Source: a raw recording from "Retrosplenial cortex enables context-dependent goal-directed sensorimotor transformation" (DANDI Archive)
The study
Thirsty head-fixed mice can lick for water within 1 s of a brief single-whisker deflection, rewarded only in one of two background noises, which alternate every 20 trials; licking after a tone is always rewarded. The authors ask how context changes cortical activity from sensation to movement.

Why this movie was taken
It is one of many sessions imaging left dorsal cortex through the cleared skull, not chosen for content. Awake female, P63; GCaMP6f in layer 2/3 excitatory neurons (line inferred); brighter means more population calcium, but blood volume and movement also alter brightness. One grey dF/F panel, each pixel's 25th percentile subtracted, -2.1% (black) to +4.8% (white); no haemodynamic, motion or bleaching correction here. Anterior right, lateral up, midline along the bottom; top right corner lies outside the brain. Single cells are not resolved. 200 frames, each averaging 15 raw frames (0.15 s), 0-29.85 s, lightly smoothed, enlarged 2x; pixels 27.8 µm (before or after enlargement unclear). Brown noise, whisker rewarded: deflections at 2.9 and 16.9 s, first licks about 3.2 and 17.2 s, both with water; no-stimulus trial at 23.5 s, no lick response. Other movements are not listed. Approximate atlas positions (x from left, y from top, %): whisker S1 (36,42), whisker S2 (34,26), auditory (26,18), tongue/jaw S1 (61,41), tongue/jaw M1 (74,52), anterolateral motor (80,66), whisker M1/M2 (70,81), retrosplenial (43,90).

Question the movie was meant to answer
Does brightness change across dorsal cortex around the whisker deflections, licks and no-stimulus trial, and if so where, when and for how long?

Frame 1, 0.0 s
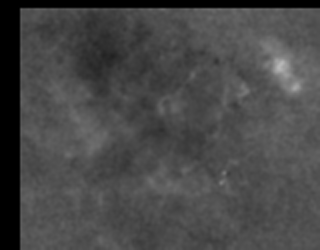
Layer 2/3 excitatory neurons across the mouse's left dorsal cortex carry GCaMP6f, so each patch reports the summed calcium of many cell bodies and processes, with blood volume and movement mixed in. A whisker deflection normally travels through brainstem and thalamus to whisker S1. From there, excitatory projections reach whisker S2 and whisker motor cortex, while tongue and jaw areas and anterolateral motor cortex help plan and drive licking. In this brown-noise block a deflection predicts water, so the experiment asks how far the sensory signal spreads and whether it becomes a lick.

At this moment, almost 3 s before the first deflection, the cortex is near its low-activity level: most areas, whisker S1 and S2 included, sit close to their own 25th percentile. The awake cortex is not uniform, though. The region around auditory cortex lies slightly lower, despite the continuing noise, and posterior and medial patches are marginally higher, probably reflecting spontaneous activity or slow blood-volume change. The strongest signal is a compact patch at the far anterolateral margin, beyond tongue/jaw M1. Local frontal activity could explain it, but so could a vessel or movement near the brain's edge; one frame cannot decide. The fine ring and specks probably follow surface vessels.

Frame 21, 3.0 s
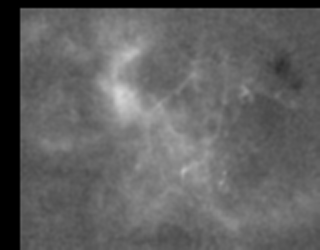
Whisker S1 and S2 have now responded to the deflection at 2.9 s. Layer 2/3 population calcium has jumped in a compact patch at whisker S1 and an adjoining lateral arm at about whisker S2. S1 rises from about 1.1 to 2.5% within one frame while the rest of cortex gains only about 0.3%. That is too fast and too focal for a blood-volume response, and fits thalamic drive to S1 and S2. Voltage imaging finds the two areas respond almost simultaneously (PMC6972923), and 0.15 s frames cannot order them. S2 was already slightly raised at 2.7 s, so a little of its signal is not stimulus-driven.

A weaker rise spreads medially toward whisker motor cortex, possibly the forward relay. Tongue/jaw M1 and anterolateral motor cortex show no focal increase yet.

Before the stimulus, spontaneous activity or blood volume was already shifting: posterolateral cortex dipped, then recovered by 2 s. The anterolateral-margin patch peaked near 1.5 s, fell by about half, and now drops abruptly below baseline with the same outline. That favours a vessel or edge movement over neural activity, and suggests the mouse is already moving just before its first recorded lick.

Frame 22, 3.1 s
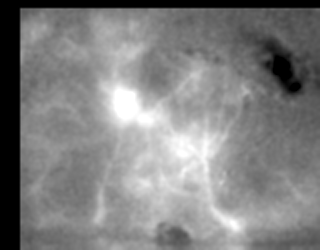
Whisker S1 is still building its response about 0.25 s after the deflection, now exceeding the display range at its core, and an adjoining focus just anteromedial to it has joined. S1 stands nearly 3% above the rest of cortex, up from about 1.9% one frame ago. The lateral arm at about S2 rises only from 2.3 to 2.8%, less than cortex as a whole, so the two areas already follow different time courses.

Signal has also jumped across medial cortex between whisker S1 and whisker motor cortex, probably in limb or trunk areas, with spread through cortical projections and body movement as plausible drives; this frame may include the first lick. Tongue/jaw areas rise modestly, and anterolateral motor cortex shows no focus.

Much of this broad rise is probably not neuronal. Branching vessels that converge on the midline brighten in place within 0.15 s, as large draining veins would if they lost blood; in other mice such veins lose haemoglobin quickly when locomotion starts (PMC11931294). A mouse expressing calcium-insensitive GFP in this task shows the same bright midline veins and a broad rise of about 1% around its first lick. Its whisker S1 does not rise above the rest of cortex, so the S1 response here is calcium. The anterolateral-margin patch turns black, so some brain movement probably adds.

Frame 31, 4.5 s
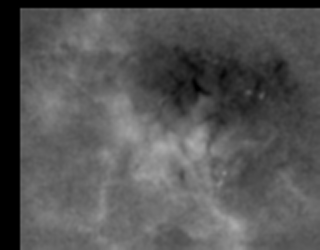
Whisker S1 ends its sensory response quickly. Its focus is much weaker by 3.3 s, faint at 3.6 s and almost lost in the surroundings by 3.9 s, as expected for a brief synaptic volley reported by fast-decaying GCaMP6f. As it fades, about when the first lick occurs, a small patch stands out near tongue/jaw S1 at 3.3 s and is mostly gone one frame later. This probably reflects tongue and jaw feedback, although a mouse without a calcium reporter shows a broad orofacial rise of over 1% around its lick, so only the focal part is likely neuronal. Anterolateral motor cortex still shows no focal rise.

At 4.2 s whisker S1 brightens again, and at 4.35 s limb/trunk cortex fires a brighter, patchy burst without a listed deflection; whisking and body movement are plausible drives. Some remains at 4.5 s.

Meanwhile lateral cortex from tongue/jaw S1 forward drops below baseline between 4.35 and 4.5 s, and curved dark vessels appear in it while the bright midline-draining veins are still fading. Dark and bright vessels are different networks. Rising blood volume in orofacial arterioles is therefore likelier than neuronal silencing, though reduced firing may add to it.

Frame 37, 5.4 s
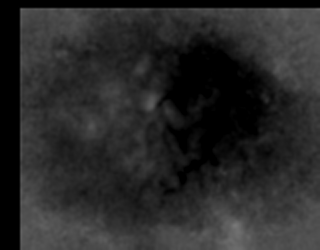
Blood now probably dominates the signal over lateral frontal cortex: arterioles dilate and extra haemoglobin absorbs GCaMP6f light. The dip around tongue/jaw S1 deepens over several frames from 4.5 s, stays near the bottom of the display range from 4.8 to 5.3 s and reaches toward tongue/jaw M1. Branching vessels darken and widen in place, extending toward the limb/trunk region. This gradual growth about 2 s after licking began fits functional hyperaemia in orofacial cortex. A mouse expressing calcium-insensitive GFP in this task dims by about 2% in the same region, reaching its minimum 1.7 s after its first lick, so no neuronal silencing is needed, although it cannot be excluded beneath the blood signal.

Faster, probably neuronal, events ride on top. A narrow curved band in limb/trunk cortex brightens at 4.8 s; at 5.1 s a broader rise links this region with whisker S1, then fades by 5.4 s. Ongoing body or whisker movement could drive both. By 5.4 s dimming covers most of cortex except the midline and margins, through wider blood-volume increase, waning activity, or both.

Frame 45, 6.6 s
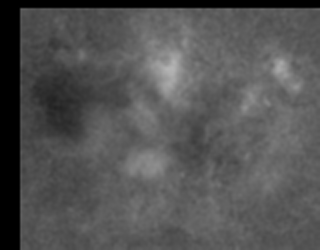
Blood volume is now falling back over orofacial and limb/trunk cortex, so GCaMP6f light returns. The broad tissue dimming lifts mostly between 5.6 and 5.8 s, leaving a sharp tree of dark surface vessels that stays in place, thins by 6.2 s and has almost gone by 6.5 s. That persistence supports haemoglobin absorption in dilated arterioles more than displacement. The quick tissue recovery may also include rising neuronal calcium.

Without a listed stimulus, layer 2/3 populations then become active in shifting patches. Cortex lateral to auditory brightens at 5.7 s, persists weakly and rises again at 6.3 s. A band near tongue/jaw S1 brightens at 6.0–6.2 s and is lost by 6.5 s, possibly licking feedback or blood clearing unevenly. A larger patch between whisker S2 and tongue/jaw S1, probably face cortex, appears abruptly at 6.3 s, dips at 6.5 s and returns more strongly at 6.6 s; a limb/trunk patch is present at 6.2 s and again at 6.6 s. Face and body movement, or spontaneous activity, could drive these. Posterolateral cortex dips meanwhile. The anterolateral-margin patch is back with its old outline, still probably non-neuronal.

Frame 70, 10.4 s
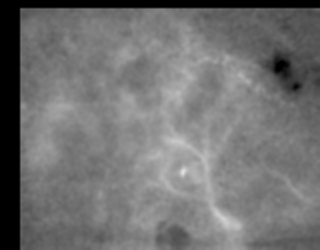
Without a listed stimulus, layer 2/3 populations keep switching between regional patterns. A posterior, probably visual, patch is active at 7.2–7.8 s and mostly gone by 8.4 s. Limb/trunk cortex also brightens, most strongly near 8.0 s, and by 9.2 s joins a focus at about whisker S1 while posterolateral cortex dips. By 9.8 s this reverses: posterior cortex rises, reaching toward auditory cortex, as the S1–limb/trunk pattern fades. Whisking and body movement could drive the former, and arousal or spontaneous activity the latter.

By 10.4 s a different, largely vascular or mechanical event has begun. The same tree of vessels that brightened around the first lick is again brighter than the tissue. It converges on the midline and barely overlaps the vessels that darkened at 5.4 s, so these are probably large draining veins losing blood rather than the same arterioles constricting. The anterolateral-margin patch flips from bright to black within a single 0.15 s frame, as it did around 3 s, so the mouse has probably moved and shifted the brain slightly as well. The accompanying widespread brightening could include arousal-related calcium, but cannot be read as purely neuronal.

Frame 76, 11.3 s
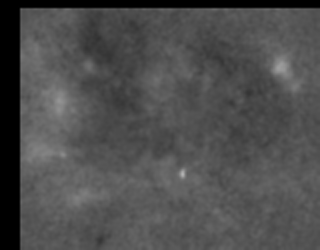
Limb/trunk somatosensory cortex fires a brief, strong population burst, most likely driven by a body movement that also disturbs the brain and its veins. At 10.5 s its layer 2/3 calcium jumps in two or three adjoining patches, possibly separate limb and trunk representations. The burst is much weaker by 10.7 s and nearly gone by 11.1 s, a decay compatible with GFP-based fast indicators such as GCaMP6f. As it fades, a focus stands out at about whisker S1 at 10.8 s and weakens by 10.9 s. With no listed deflection, self-generated whisking is plausible.

The bright midline-draining veins fade between 10.5 and 10.8 s, while the anterolateral-margin patch turns from black to bright. Both changes began together one frame before the burst's peak and end together, as expected if one movement briefly emptied the veins and displaced the brain. They probably inflate the burst's peak, but the patches are compact and do not follow the vessels.

Posterior, probably visual, cortex stays modestly active, shifting between patches, while cortex lateral to auditory dips from 10.7 s. By 11.3 s most somatosensory and frontal cortex is back near baseline.

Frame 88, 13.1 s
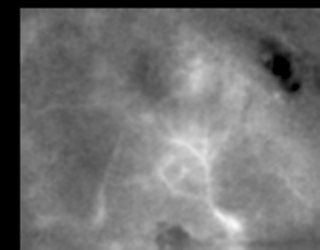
Without a listed stimulus, layer 2/3 activity moves from auditory cortex into a broad sensorimotor episode, probably driven by whisking, facial and body movement. At 11.6 s a patch covers about auditory cortex while whisker S1 and neighbouring cortex dip; by 11.8 s it extends toward whisker S2. A self-made sound or spontaneous activity could explain it, as the noise is continuous.

At 12.2 s probable face cortex, lateral to tongue/jaw S1, rises strongly, with weaker foci at whisker S1 and about anterolateral motor cortex. The anterolateral-margin patch darkens in that same frame, so the episode begins with a movement that may inflate it. Whisker S1 takes over by 12.3–12.4 s, ringed by face and limb/trunk activity, while the margin patch is bright again and no vein tree is visible, so this part is probably neuronal. By 12.8 s S1 has weakened while limb/trunk cortex stays active.

At 13.1 s the margin patch is black and the midline-draining veins stand out sharply, their trunk reaching toward whisker motor cortex. Venous emptying and brain movement probably dominate the wide brightening here.

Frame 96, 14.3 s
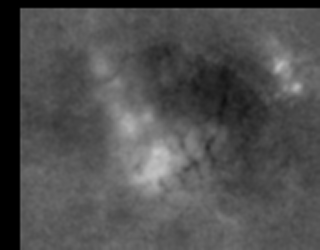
Whisker and limb/trunk somatosensory cortex fire a strong joint burst without a listed stimulus, most likely driven by self-generated whisking and body movement. By 13.5 s layer 2/3 calcium rises in a band from about whisker S2 through whisker S1, and in limb/trunk cortex. A focus at or just medial to whisker S1 is strong by 13.7 s. Limb/trunk cortex peaks later, exceeding the display range most widely at about 14.0 s with a separate, possibly forelimb, spot at its anterior edge, and a spot at about S2 is brightest at 14.1 s. All are much weaker by 14.3 s. Frontal motor areas show no matching focus.

Displacement and venous emptying cannot easily explain this: the bright vein tree vanishes and the anterolateral-margin patch turns from black to neutral by 13.5 s, then stays bright at 13.8–14.1 s while the burst peaks.

Around tongue/jaw S1, tissue darkens from about 14.1 s and dark vessels cut into limb/trunk cortex by 14.3 s. This resembles 5.4 s and comes about 2 s after the face-cortex rise, so blood-volume absorption is likely, though neuronal suppression remains possible.

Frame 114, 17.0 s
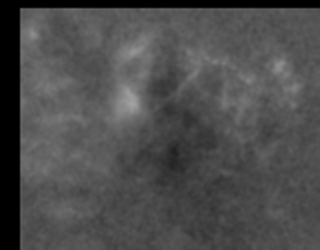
Whisker S1 and S2 have responded to the second deflection, at 16.9 s. Layer 2/3 calcium rises in a compact focus at whisker S1 and an adjoining lateral patch at about S2, a pattern absent at 16.5 s and matching the first trial at 3.0 s. The rest of cortex has not changed, no vein tree has appeared and the first lick is still to come, so this is probably the thalamus-driven sensory volley at its cleanest. Limb/trunk cortex has fallen to or slightly below baseline, and whisker motor, tongue/jaw and anterolateral motor areas show no clear focal rise yet.

Before it, dark vessels between limb/trunk and orofacial cortex stayed in place, widest at about 14.9–15.0 s, thinner at 15.2 s and gone by 15.9 s, which fits a blood-volume surge. By 16.1 s some vessels were brighter than tissue, from haemoglobin undershoot or movement.

Spontaneous or movement-related patches also arose: cortex lateral to auditory from 15.3 s, peaking near 15.5 s, with probable face cortex; a broad S1–limb/trunk rise from 15.9 s; then a compact limb/trunk focus strongest at 16.2–16.4 s and fading by 16.5 s. The volley therefore arrived on recently active cortex.

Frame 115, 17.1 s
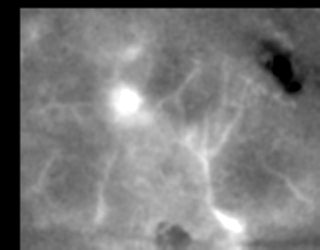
Whisker S1 is building its sensory response to the second deflection, repeating the first trial's course: about 0.25 s after the stimulus its compact layer 2/3 focus exceeds the display range, standing about 2.7% above the rest of cortex, and a weaker anteromedial extension has joined it. The lateral patch at about S2 persists but has grown far less. A lone S1 hotspot against modest surroundings is hard to explain by blood or displacement, so continued synaptic recruitment plus GCaMP6f's rise time is likelier.

Medial and limb/trunk cortex, near or below baseline one frame ago, is now broadly brighter. Spreading excitation and preparatory or early licking movement could contribute. However, the midline-draining veins brightened within the same 0.15 s and the anterolateral-margin patch turned black, the combination seen at 3.1 s and, for the veins and broad rise, in a mouse without a calcium reporter. Venous emptying and brain movement are therefore probably large. The brightest frontal signal, near whisker motor cortex, is a wedge continuous with the vein trunk and cannot count as motor activation. Tongue/jaw and anterolateral motor areas show no distinct focus, though the first lick is due about now.

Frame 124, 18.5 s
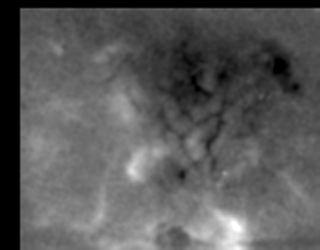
Licking now adds an orofacial response to the fading sensory one. From 17.4 s, just after the first lick, signal rises broadly lateral and anterior to the estimated tongue/jaw S1 position, with a compact focus at about forelimb cortex that lasts to 18.3 s. Tongue, jaw and forelimb feedback are plausible drives. A mouse without a calcium reporter also brightens by over 1% here when it licks, so the compact forelimb focus is the safer neuronal signal. Anterolateral motor cortex shows no comparable focus. Whisker S1 falls by half by 17.7 s, then partly recovers to 18.2 s, as it did at 4.2 s in trial one; self-generated whisking may drive this. A separate posterolateral focus flashes at 17.7–18.0 s.

Between 18.2 and 18.5 s, orofacial cortex switches from bright to dim. Curved dark vessels appear while the midline-draining veins are still bright, so these are different vessels, probably dilating arterioles; by 18.5 s the dark tree is extensive. Because the anterolateral-margin patch stays black throughout, absorption by increased blood volume fits better than a new brain shift, though reduced neuronal activity may contribute. A curved limb/trunk band also brightens at 18.5 s, as at 4.8 s, possibly with body movement.

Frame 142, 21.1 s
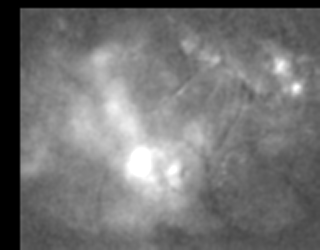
Orofacial cortex completes another probable blood-volume surge after licking. Its dark vessels are widest at 18.9–19.1 s, about 1.7–1.9 s after the first lick, thin by 19.4 s, and are mostly gone by 20.7 s. Tissue around them briefly darkens again at 19.8 s, so recovery is not smooth. The anterolateral-margin patch turns from black to bright by 19.4 s while the tree persists, further favouring haemoglobin absorption over displacement.

Limb/trunk cortex then fires twice without a listed stimulus. Its curved band at 18.5 s is lost by 18.9 s. A first burst, linked to whisker S1, appears at 19.4 s with posterior, probably visual, foci and peaks at 19.5–19.7 s in a limb/trunk cluster bright enough to exceed the display range. It has fallen by more than half by 20.0 s, while cortex lateral to auditory rises briefly. A second burst then builds: the cluster strengthens through 20.9 s, whisker S1 joins from 20.7 s, and by 21.1 s its posterior focus exceeds the display range beside a smaller anterior one, with a band through S1 to about S2. This resembles 14.1 s, so body movement with whisking is plausible; receding blood may exaggerate the rise.

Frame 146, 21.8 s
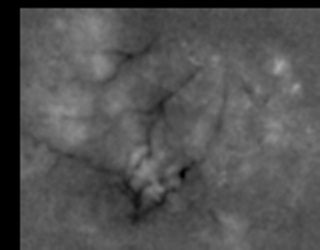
Limb/trunk and whisker somatosensory cortex bring their joint burst to a peak, and blood then probably takes over the signal in the same territory. At 21.3 s layer 2/3 calcium exceeds the display range in a continuous band from about whisker S1 to limb/trunk cortex, with a bright focus at about S2 and a separate, probably forelimb, spot. Whisking with body movement remains the likeliest drive. Most of this collapses by 21.5 s, leaving a fading limb/trunk cluster.

Vessels then darken around that cluster from 21.6 s and form a sharp tree by 21.8 s. One dark spot at its anterior edge, already a faint notch at 21.3 s, deepens in place. Arteriole dilation after the activity that began near 19.4 s fits this, and the anterolateral-margin patch stays bright, arguing against a large brain shift. However, the final darkening is fast, so movement may add to it.

Posterior, probably visual, cortex and cortex lateral to auditory stay modestly active as the burst ends.

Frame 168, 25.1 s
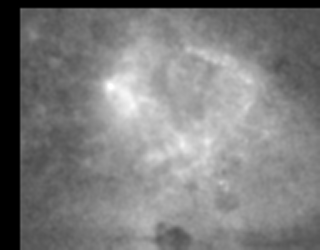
Whisker S1 and S2 are active around the no-stimulus trial at 23.5 s, but not as after a deflection. A curved S2–S1 band begins to rise at 23.3 s, before the trial, climbs gradually to about 2% at 23.7 s and is lost by 24.2 s. Its slow start favours spontaneous activity or whisking; no abrupt, compact S1 focus exceeding the display range appears, as at 3.1 and 17.1 s. No broad brightening or bright vein tree follows, in keeping with the absence of a lick. A small focus between tongue/jaw S1 and M1, present at 23.4 s and again at 24.4 s, also precedes the trial.

Earlier, limb/trunk cortex darkened around stationary vessels, most at 22.1 s, which thinned by 22.8 s, supporting hyperaemia after its burst. Auditory cortex and its lateral neighbour burst at 22.4 s, followed by a broad rise over S1, S2 and orofacial cortex while posterior cortex dipped deeply, then recovered.

By 25.1 s whisker S2 and S1 are strongly active, with limb/trunk and orofacial margins. Whisking with body movement is the likeliest drive; the anterolateral-margin patch is darkening, so brain movement probably inflates the widespread rise.

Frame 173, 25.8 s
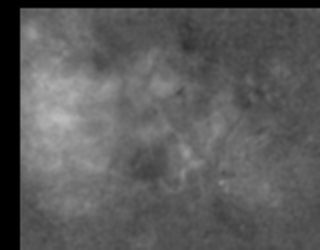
Layer 2/3 activity is shifting from the whisker-centred burst to posterior, probably visual, cortex. The widespread rise recedes mostly by 25.4 s. The dark midline spot and the darkened anterolateral-margin patch also vanish between 25.2 and 25.4 s, so the brain probably moved back, and displacement had inflated that rise. A compact focus between whisker S1 and S2 outlasts this return, fading gradually until it blends into its surroundings by 25.8 s. That favours real neuronal calcium there, with whisking the likely drive.

Posterior cortex, low at 25.1 s, brightens steadily from 25.2 s around a more active core. Since its rise continues after the apparent shift, visual-population activity is likely. The exchange resembles 9.8 s and may follow a change in movement or arousal.

From 25.6 s a patch just posterior to limb/trunk cortex dips, and lateral orofacial cortex darkens by 25.8 s. Waning activity or early blood-volume increase could explain either.

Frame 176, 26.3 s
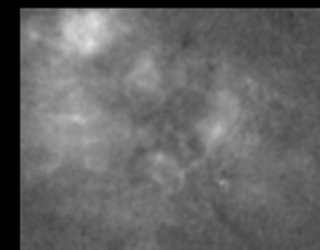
Auditory cortex, with its lateral neighbour, has just fired an abrupt population burst. Layer 2/3 calcium was only slightly raised there at 26.1 s, then jumped within one 0.15 s frame into a compact patch with a brighter medial edge. That is too fast for blood volume, and no comparable jump or vessel tree appears elsewhere, so displacement is unlikely. No tone is listed here; an incidental or self-made sound is plausible, as is spontaneous activity, since a similar burst occurred at 22.4 s.

Posterior, probably visual, cortex is meanwhile fading, leaving a narrow active streak. Near the tongue/jaw S1–M1 border, a focus appears at 25.9 s and grows into a laterally extending band, probably with facial or forelimb movement.

The dip posterior to limb/trunk cortex deepens at 25.9 s, then gives way to a small active focus between 26.1 and 26.3 s. Such quick recovery favours waning and returning neuronal activity over the early blood-volume increase I had left open.

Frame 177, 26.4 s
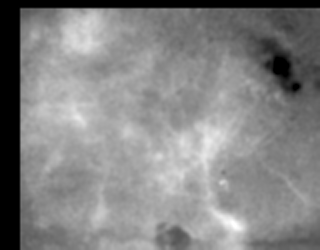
The mouse has probably just moved its body, mixing venous and displacement artefacts with any real sensorimotor calcium. Within 0.15 s the anterolateral-margin patch turns black, the dark midline spot returns, the midline-draining veins brighten and most of cortex brightens with them. This is the combination seen around both first licks, and a mouse without a calcium reporter shows the veins and broad rise when it licks, so rapid emptying of large veins together with some brain shift is likely. Limb/trunk cortex also brightens in several patches, as body feedback would produce, but they adjoin the tree, so their size cannot be trusted.

The strongest frontal signal, a wedge near whisker motor cortex, continues the tree's trunk. Its return without a listed deflection strengthens the view that the similar wedge at 17.1 s was not stimulus-driven motor activation. The band at the tongue/jaw S1–M1 border has merged into the tree's upper branches and can no longer be followed.

Auditory cortex is probably already past its burst: its patch stays in place, but it now stands only about 1.5% above the rest of cortex, down from 2.5% one frame ago, so a brief neuronal event remains likely there.

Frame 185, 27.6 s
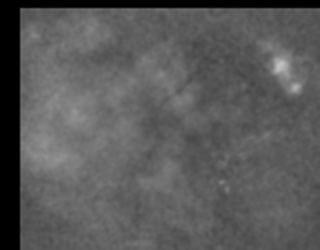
Limb/trunk cortex keeps firing after the vessel artefact has gone, so the mouse's movement probably drove a real somatosensory burst. By 26.6 s the bright tree and the wedge near whisker motor cortex have vanished, yet limb/trunk calcium is stronger and more compact, with smaller foci around whisker S1 and S2. Some displacement persists, because the anterolateral-margin patch is still black; by 27.0 s it is bright. The limb/trunk burst is already weaker at 26.9 s and largely spent by 27.2 s, a decay compatible with GCaMP6f. Auditory cortex had lost most of its signal by 26.6 s, supporting a brief burst there.

Activity then passes to posterior, probably visual, cortex, strongest near 26.9 s, and to a probable face-cortex focus that sharpens by 27.2 s and fades by 27.4 s. By 27.6 s frontal and orofacial cortex are back near baseline or slightly below, with modest posterior activity remaining. No dark vessel tree stands out, so waning neuronal activity probably explains most of the fall, though early blood-volume increase could contribute.

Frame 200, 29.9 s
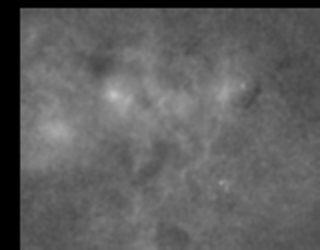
Without a listed deflection, layer 2/3 activity passes from orofacial and frontal cortex to whisker S1, probably with a bout of facial movement and whisking. First, whisker S1 and limb/trunk cortex dim at 27.9 s, deepest in limb/trunk by 28.4 s; blood volume after its burst or reduced firing could explain this. Cortex lateral to auditory brightens briefly at 28.4–28.7 s.

By 28.8 s calcium rises strongly around tongue/jaw S1, extending anteriorly, and weakly at about anterolateral motor cortex, while posterior, probably visual, cortex is active. By 29.1 s the orofacial rise has receded and whisker S1 switches from below the rest of cortex to a focus about 1.6% above it. The anterolateral-margin patch is still bright, favouring neuronal activity.

Vessels around orofacial cortex also brighten at 29.1 s. They are not the midline-draining veins, which stay unchanged in this frame, and partly overlap the vessels that darkened after licking, so constricted arterioles may contribute. From 29.3 s the margin patch darkens and most cortex brightens, so movement probably adds. By 29.9 s the tree has faded, leaving a small focus between whisker S1 and S2, another near tongue/jaw S1, and posterior activity. Whisker S1's late burst shows that its strong activation alone does not identify a stimulus.

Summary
Whisker deflections normally excite thalamus, then layer 2/3 of whisker S1 and its partners; licking recruits orofacial sensorimotor cortex. Here, whisker S1 and about S2 responded within one or two frames of both deflections (3.0 and 17.0 s), before the first licks. S1 exceeded the display range at 3.1 and 17.1 s, fell by about half within 0.5 s, and partly re-brightened at 4.2 and 18.2 s. Around licking, the midline-draining veins and much of cortex brightened abruptly; orofacial signal rose (3.3 and 17.4–18.2 s), then dimmed as a different set of vessels darkened, deepest near 5.0–5.3 and 19.0 s, probably through arteriole dilation.

Much activity had no listed stimulus. Limb/trunk cortex, often with whisker S1, burst at 10.5, 13.7–14.1, 19.5–19.7, 20.7–21.3 and 26.6 s, probably with body movement and whisking. Posterior, probably visual, cortex rose near 7.2–7.8, 9.8, 25.8 and 26.9 s. Abrupt brightening of the same veins with a flip at the anterolateral margin (10.4, 13.1 and 26.4 s) probably marks movement, through venous emptying and brain shift.

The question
Partly answered. Yes, brightness changes. Both deflections gave a compact rise at whisker S1 and about S2 (3.0–3.1 and 17.0–17.1 s), S1 reaching 2.7–2.9% above the rest of cortex and lasting roughly 0.5–1 s. A mouse expressing calcium-insensitive GFP in this task showed no such S1 focus, so this is calcium. It did show bright midline veins, a broad medial and frontal rise of 1% or more around its lick, and orofacial dimming 1.7 s after it. The medial, near-whisker-motor and broad orofacial changes here therefore cannot be assigned to neurons; the compact foci near tongue/jaw S1 (3.3 s) and forelimb cortex (17.4–18.3 s) are safer. Anterolateral motor cortex showed no clear focus. Orofacial dimming lasted about 1.5–2 s. Around the no-stimulus trial a weaker S1–S2 band rose gradually from 23.3 s, before the trial, to about 2% at 23.7 s and ended by 24.2 s; no built-up S1 focus or broad lick-like rise followed. S1's strong uncued activity (21.3, 25.1 and 29.1 s), only two whisker trials and one rewarded context prevent conclusions about context.

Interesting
1. Two vascular networks behave oppositely around licking: midline-draining veins brighten at once, as if losing blood, and orofacial arterioles darken about 2 s later. Fast emptying of draining veins at locomotion onset is known in mice (PMC11931294). The venous change also accompanied uncued events (10.4, 13.1 and 26.4 s), so movement rather than water may trigger it. Confident that the networks differ, less of the mechanism. Test: image haemoglobin at a calcium-independent wavelength, with face and body video.

2. Limb/trunk and whisker cortex repeatedly burst together, sometimes giving way to posterior cortex (9.8 and 25.8 s). This could mark switches in movement or arousal. The pattern is moderately certain, the cause a guess. Test: align motion-corrected activity to whisker and body video and pupil size; check whether pre-trial state changes S1's response or licking.

3. Auditory cortex and its neighbours burst abruptly without a listed tone (11.6, 15.5, 22.4 and 26.3 s), despite continuous noise. Self-made sounds, noise fluctuations or spontaneous activity could explain this, as could brief whisker and body twitches, which drive some auditory cortex neurons in other mice (PMC13326863). Confident of the 26.3 s event, not its source. Test: record sound at the ear with whisker and body video, and replay identical noise.

